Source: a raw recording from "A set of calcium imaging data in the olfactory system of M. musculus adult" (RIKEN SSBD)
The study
In vivo two-photon GCaMP imaging of sensory neuron cell bodies, their axon terminals in olfactory bulb glomeruli, and mitral/tufted cells, comparing activity during nasal airflow and during odors at several dilutions.

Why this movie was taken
It is one trial of many in that comparison and was not chosen for what it shows. A living, tracheotomized adult mouse, with GCaMP3 (brighter when calcium rises) in mitral/tufted cells; that these are dendrites in glomeruli is inferred. Odor guaiacol 1:1000 (inferred from the file label) for 12 s; artificial sniffing, one cycle per 0.6 s (inferred). Stimulus times are not recorded; onset near 55 s is inferred. Both panels show the same 187 x 32 µm strip, 0.66 µm per pixel. Top: fluorescence in gray, fixed contrast. Bottom: dF/F against the 48-53 s mean, blurred by 4 µm: black no change, red +30%, yellow +80%, white +150% or more, blue -25%, cyan -50%. Detector offset is not subtracted. Frames are 0.101 s apart, each the mean of 3 scans, from 48.0 to 75.9 s of an 81 s recording. No motion or bleaching correction; no breathing trace.

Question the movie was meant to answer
Does fluorescence change around the odor exposure, where in the strip, with what time course, and does it follow the sniff cycle?

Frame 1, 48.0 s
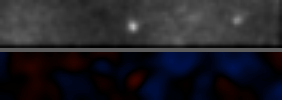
Mitral and tufted cells, the olfactory bulb's output neurons, are at rest here, about 7 s before the inferred odor onset. Each normally sends an apical dendrite into one glomerulus, where axons of sensory neurons sharing one odorant receptor release glutamate onto its tuft; periglomerular and short-axon cells shape that input, and granule cells inhibit the lateral dendrites deeper down. Depolarization admits calcium through voltage-gated channels and NMDA receptors, and GCaMP3 brightens. Because its signal rises and decays over hundreds of milliseconds, 0.6 s sniffs may appear only as a shallow ripple. Guaiacol, drawn through the nose, will test whether these dendrites are excited, suppressed or sniff-locked; airflow alone can also drive them, since some sensory neurons are mechanosensitive.

The tissue shows diffuse, mottled resting fluorescence, as expected of interwoven fine dendrites, without clear glomerular borders. Two compact bright spots, several micrometres across, stand out; they could be thick dendrites in cross-section, small cell bodies or strongly labelled debris, and brightness alone does not mean activity. Calcium sits near baseline: the changes are weak, patchy increases and decreases, including a slight rise at the brighter spot, and in one frame they cannot be separated from photon noise or small tissue movement.

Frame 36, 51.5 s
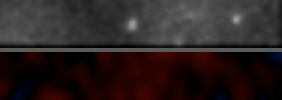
The mitral and tufted dendrites stay close to rest, but their fluorescence already carries the sniff rhythm. A ripple with a period of about 0.6 s runs through most of the strip, swinging about 4-6% peak to trough. It is strongest between the two bright spots and only about 2% at the peripheral edge. The half around the spots also drifts up by roughly 5% over several sniffs, from just below to just above the baseline mean.

Odor cannot be the cause, since its inferred onset is still seconds away. Airflow can excite mechanosensitive sensory neurons, so each artificial inhalation may release a little glutamate onto the tufts. In other work with artificial inhalation, clean-air responses were present but rare (PMC6597857), so this is only a possibility. The two spots ripple by a similar fraction, and although their sideways position does not oscillate, a rhythmic focus change or pulsing of blood volume remains possible. The spots show no calcium transient of their own. The ripple sets the floor that any odor response must exceed, and single moments taken at different points of the cycle can look like a rise or a fall.

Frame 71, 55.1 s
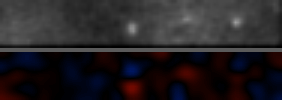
The mitral and tufted dendrites show no convincing calcium response up to the inferred odor onset; what changes is mainly the tissue's position. Both bright spots shift the same way across the strip's short axis, by about 2 µm, gradually from about 52.5 to 54.4 s. The brighter spot therefore leaves a decrease on the side it vacated and an increase on the side it entered. The fainter spot shows a weaker version, and a bright patch at the strip's edge largely disappears. Calcium entry would brighten a dendrite in place rather than produce such pairs. The cause is probably slow brain movement, perhaps from vascular or postural changes, which this movie cannot distinguish.

The 0.6 s ripple continues at a swing of about 4-6%, while fluorescence averaged over each sniff stays within about 3% of baseline. The dendrites therefore keep a weak airflow-linked rhythm, or a movement that mimics one, without lasting excitation. Absence of a response at 55.1 s is uninformative if odor has only just arrived, since receptor transduction, synaptic transmission and GCaMP3 all add delay.

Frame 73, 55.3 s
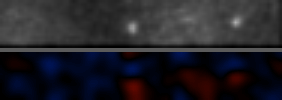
The mitral and tufted dendrites still show no resolvable calcium response, about 0.3 s after the inferred odor onset. The half of the strip away from the bright spots turns weakly negative at 55.3 s, but it was mixed 0.1 s earlier, so this is no larger than frame-to-frame flicker and does not show inhibition. The patch of increase between the two spots shrinks and then broadens, again without a steady climb. Both spots hold their displaced positions and keep their paired decrease and increase, so the tissue shift persists rather than reversing.

This silence is not evidence that guaiacol fails to drive these dendrites. The interval covers only a third of a sniff cycle, so odor may not yet have been drawn across the epithelium. Even after inhalation, receptor transduction through cAMP and its channels, then synaptic transmission, typically take a hundred milliseconds or more, and GCaMP3 adds its own lag.

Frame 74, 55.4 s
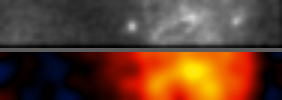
The mitral and tufted dendrites between the two bright spots, and around the more peripheral one, now fire together. Within about 0.1 s, fluorescence goes from near baseline to roughly 40-80% above it across a zone about 75 µm wide. That size, with a fairly sharp outer edge and tissue beyond it unchanged, fits one glomerulus whose tufts share sensory input, a border that resting fluorescence did not reveal. Guaiacol has probably reached the epithelium on a sniff, and a synchronous glutamate volley is opening NMDA receptors and voltage-gated calcium channels. About 0.4 s after the inferred onset is a plausible delay.

Fine strands brighten around a dark oval, perhaps an unlabelled cell or vessel. The spots barely move and do not brighten comparably, so neither displacement nor the spots explain the rise. A weaker increase toward the silent half may be out-of-focus light or sparser dendrites. Airflow alone seems less likely, since earlier sampled moments showed nothing this large; sniff locking needs later cycles.

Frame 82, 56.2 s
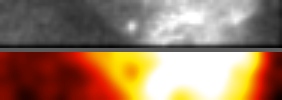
The active dendrites quickly reach a strong calcium response and then hold it. Fluorescence climbs past 150% above baseline across the core by 55.7 s, eases at 55.9 s, and returns by 56.2 s. The fast rise suggests synchronous sensory glutamate release, probably amplified within the glomerulus by glutamate spillover and dendritic coupling. The dip and recovery span about one 0.6 s sniff, so guaiacol may be re-driving the tufts with each inhalation, but one cycle cannot establish that, and the saturated display hides the core's true peak.

Tissue around the more central spot lags, then rises 50-80% up to a sharp oblique border, correcting the earlier width of 75 µm to roughly 95-125 µm. It could be a sparser part of the same glomerulus or a neighbouring one. That spot itself barely brightens, so it is probably not a responsive dendrite. The silent half gains only a faint, diffuse rise, perhaps scattered or out-of-focus light, with no suppression visible.

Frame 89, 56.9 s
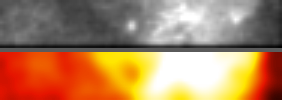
The strongly driven dendrites now show a second dip and recovery, strengthening the case that they follow the sniff cycle. Core fluorescence sags below 150% above baseline by 56.5 s and rebounds by 56.7 s. This dip comes about 0.6 s after the one at 55.9 s, as expected if each inhalation renews sensory glutamate release and calcium is partly cleared between. Tissue around the central spot dips too, suggesting shared drive, though slight dimming of the spot leaves room for a small focus shift.

The formerly silent half climbs from roughly 10-15% to 30-45% above baseline, and its mottled dendrites brighten in place. It keeps rising while the core dips, so scattered light, suggested earlier, cannot be the main cause. A second, weaker glomerulus is probably being recruited, perhaps by less sensitive receptors or by input building over sniffs. Tissue beyond the core's peripheral edge gains much less, arguing against a field-wide brightening.

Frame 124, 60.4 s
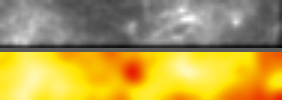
The core's mitral and tufted dendrites now pulse with every sniff while their average calcium falls. Core fluorescence peaks at 57.3, 57.9, 58.5, 59.1, 59.7 and 60.3 s, and each pulse swings by 40-50% of baseline, several times the resting ripple. Each inhalation probably renews sensory glutamate release, and calcium partly clears between. The more central spot shows no 0.6 s sway, so sideways movement does not explain this.

Averaged over each sniff, the core declines steadily from at least 130% above baseline to about 80%. Guaiacol is presumably still present, so this looks like adaptation. In other work, habituation of glomerular responses after a long odor came mainly from weaker sensory-neuron drive rather than depression in the bulb (PMC4585128), though periglomerular inhibition could add to it here.

The weaker, formerly silent half instead climbs to about 105% by 58.7 s and then nearly levels off, with a shallower ripple of about 10%. Its mottled, roughly ring-like dendrites brighten in place, strengthening the case for a second, slower glomerulus. Darker tissue between the two also rises, perhaps from sparse dendrites or out-of-focus light.

Beyond the core's peripheral edge, a small patch reaches about 70% by 58.7 s, so the weak gain noted there was a delay. These opposite time courses argue against bleaching or a uniform brightness change. The central spot dims and blurs, suggesting focus drift.

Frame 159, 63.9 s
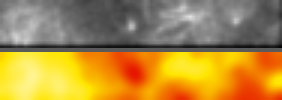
The two responding groups of dendrites continue to diverge, and both now pulse at the sniff period. Averaged over each sniff, the core slips from about 80% to 56% above baseline. Its peaks fall from about 100% to 70% and its troughs from about 60% to 40%, so each inhalation still drives it by 30-40% of baseline. The slower group eases only from about 110% to 100% and now exceeds the core, with pulses of about 11%. Its pulses peak about 0.15 s before the core's, or equally well 0.45 s after them in a repeating cycle, so one shared brightness or focus change cannot make both.

Whole-nose desensitization or fading odor delivery should weaken both groups similarly; separate time courses instead suggest adaptation or local inhibition specific to each glomerulus, as expected if they carry different receptors. Different sniff timing would fit receptors that differ in sensitivity.

Darker tissue between them falls to roughly 55%, sharpening both borders. The patch beyond the core's peripheral edge stays near 70-75% and hardly pulses, so it does not simply carry light from the core.

Some core loss may be movement of about 1 µm: its dark oval stretches into an oblique slit and a strand beside it fades. The central spot becomes compact and bright again without a matching calcium rise, so its earlier dimming was probably a focus shift.

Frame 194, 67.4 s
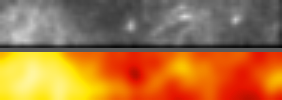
The early-responding core keeps losing average calcium while each sniff still drives it, and the slower group now weakens too. The core's sniff-averaged fluorescence slides smoothly from about 56% to 39% above baseline. Its peaks fall from about 70% to 54% and its troughs from about 40% to 26%, so the swing is now large relative to the mean. Calcium clears further between inhalations, leaving a weak, well-separated volley each cycle.

The slower group declines from about 100% to 85% by 67.0 s. Its pulses deepen to almost 20%, with peaks still about 0.15 s ahead of the core's. As its average drops it may be leaving a range where the indicator or the dendrites were near saturation, which would let the rhythm show more clearly.

Both declines begin well before the inferred odor offset near 67 s, so odor removal cannot have started them. Adaptation or inhibition within each glomerulus remains likelier, and it has gone further in the core. Strands and both spots stay recognizable and within about 1 µm of place, so movement explains little of the loss.

Tissue between the groups falls to about 45%, and the patch beyond the core's peripheral edge slips to roughly 65%. Both may partly reflect less out-of-focus light. The slower group's persistence at 67.4 s does not prove that firing outlasts guaiacol, because odor clearance and GCaMP3 decay both lag.

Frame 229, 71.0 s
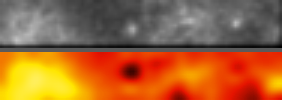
The mitral and tufted dendrites rally, and then only the slower group begins to recover. Near 67.7 s the slower group skips its usual trough, and its sniff-averaged calcium climbs from about 90% to 110% above baseline by 68.0 s. It holds near 105% until about 69.2 s and falls to about 73% by 71.0 s. The core rises more gently, from about 39% to 54% by 69.2 s, then stays there. Its pulses grow from about 28% to 37%, with peaks near 73% and troughs near 36%, so each sniff drives it harder than just before.

The rally is centred about 12.2 s after the response began. In three repeat trials it follows by 12.1-12.3 s, although those responses start up to 0.5 s from this one. The end of the 12 s exposure therefore probably triggers it. Falling odor might relieve adaptation or inhibition, and some mitral and tufted cells in other work respond to a drop in concentration (PMC6397952). A change in flow as the odor valve closes is another possibility.

Pulses and calcium outlasting the exposure suggest odor lingering in mucus or tubing, or sustained firing.

Movement complicates amplitudes: both spots shift about 2 µm across the short axis, mostly from 68.6 to 69.8 s. The near-baseline hole beside the central spot marks its vacated position, not inhibition. The patch beyond the core's peripheral edge stays near 60-70%.

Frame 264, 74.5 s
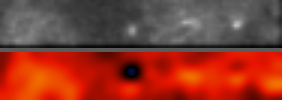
The slower group's mitral and tufted dendrites return toward rest while the core keeps answering each sniff. The slower group's sniff-averaged calcium falls smoothly from about 73% to 35% above baseline. The core eases only from about 55% to 46%, and its pulses still swing about 37%, from peaks near 70% to troughs near 30%. The two averages cross near 72.7 s, so the core is again the more active group. The slower group also pulses, by about 16%, still peaking about 0.15 s before the core.

The recovery is therefore specific to each glomerulus, as the adaptation was. A shared fading drive is probably common to both, but the core may respond to lower guaiacol concentrations, or recover from adaptation as the odor fades, which would offset the loss. Late inhibition confined to the slower group would look similar.

Sniff-timed pulses about 7.5 s after the inferred offset fit lingering odor carried in by each inhalation better than slow calcium clearance alone, which would not be rhythmic. They could instead be airflow acting on still-excited dendrites.

Tissue between the groups falls to about 25%, and the patch beyond the core's peripheral edge to about 47%. Both spots shift back by 1-1.5 µm near 72 s and return by 73.3 s. The hole beside the central spot dips slightly below baseline as surrounding signal falls over a vacated position, so this is not evidence of inhibition.

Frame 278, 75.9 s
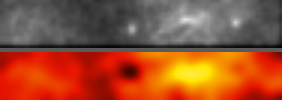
The mitral and tufted dendrites of both groups still pulse once per sniff while their average calcium stays above rest. The core leaps to a peak at 74.7 s, falls to a trough at 75.1 s, peaks again at 75.3 s, sinks at 75.7 s and is rising again at 75.9 s. Averaged over the core, these pulses run from about 25% to 64% above baseline; around its bright strand they run from about 40% to 85-90%. The intervals match the 0.6 s cycle, as expected if each inhalation renews a glutamate volley. Both spots hold position, so sideways motion cannot explain this, and rhythmic focus change is unlikely to give such different swings in neighbouring tissue.

The slower group follows the same rhythm with weaker pulses, from about 23% to 37%. It peaks at 74.6 and 75.2 s, about 0.15 s before the core. A timing difference between neighbouring glomeruli is what receptors of different sensitivity, or different local inhibition, could produce within one sniff.

The core's pulses are about seven times larger than its ripple at rest, so airflow alone is an unlikely cause unless the dendrites remain sensitized. Guaiacol lingering in mucus or tubing is the simpler explanation. The patch beyond the core's peripheral edge stays near 45% with little rhythm, so sniff following is not uniform across the strip.

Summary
Mitral and tufted cells receive glutamate from sensory axons in glomeruli. Their depolarization admits calcium, which GCaMP3 reports with a lag. From 48.0 to 55.3 s the dendrites stayed near rest, with a 0.6 s ripple of about 5% and a 2 µm tissue shift. At 55.4 s a core around the dark oval responded together, exceeding 150% above baseline by 55.7 s, and then pulsed at every sniff to the end of the movie. Averaged over each sniff, the core fell steadily from at least 130% at 56.9 s to about 39% at 67.4 s. A second group rose about 2 s later, reached about 110% by 60.4 s and eased to 85% by 67.0 s, so the ranking reversed. Adaptation or local inhibition in each glomerulus probably contributed. Both groups rallied near 67.6 s. The slower group then fell to about 30%, while the core held near 50% and kept pulsing. Neither had returned to rest by 75.9 s.

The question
The movie answers most of it. Fluorescence clearly changes near the inferred odor onset: a fast, declining core and a slower, more sustained group, with a delayed patch beyond the core's peripheral edge. That these are separate glomeruli is inferred. The time course follows a 0.60 s rhythm, matching the inferred sniff. Core pulses swing 28-50% of baseline from about 57 to 75.9 s, and the slower group pulses by 10-20%. In this trial and three repeats the response begins at the same point of the rhythm, although its start varies by 0.8 s, either because odor enters on inhalation or because delivery was timed to the sniff. Without a breathing trace, the phase relative to inhalation is unknown. Without stimulus times or a no-odor control, guaiacol's causal role is strongly suggested rather than proven.

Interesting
1. The two groups pulse at different times in the sniff. The slower group peaks about 0.15 s before the core (or 0.45 s after, in a repeating cycle), and repeats give 0.13-0.16 s. This could reflect receptor sensitivity or local inhibition. Confidence is high for the offset and low for its cause. Recording airflow and imaging sensory terminals across dilutions would test it.

2. A rally comes about 12.2 s after the response began, and 12.1-12.3 s after it in three repeats, so it probably marks the end of the 12 s exposure. Falling odor may relieve adaptation or inhibition; some mitral and tufted cells respond to a concentration drop (PMC6397952). A flow change at valve closure must be excluded. Measuring odor and flow at the nose and varying exposure length would distinguish these.

3. The 0.6 s ripple precedes the odor. In all four trials the core's resting peak comes about 0.1 s later in the cycle than its odor pulses, a fixed relation that ties both to one rhythm. Airflow-sensitive input is possible, but rhythmic focus or blood-volume change is not excluded. Stopping the artificial sniff, or imaging a calcium-insensitive marker, would decide.

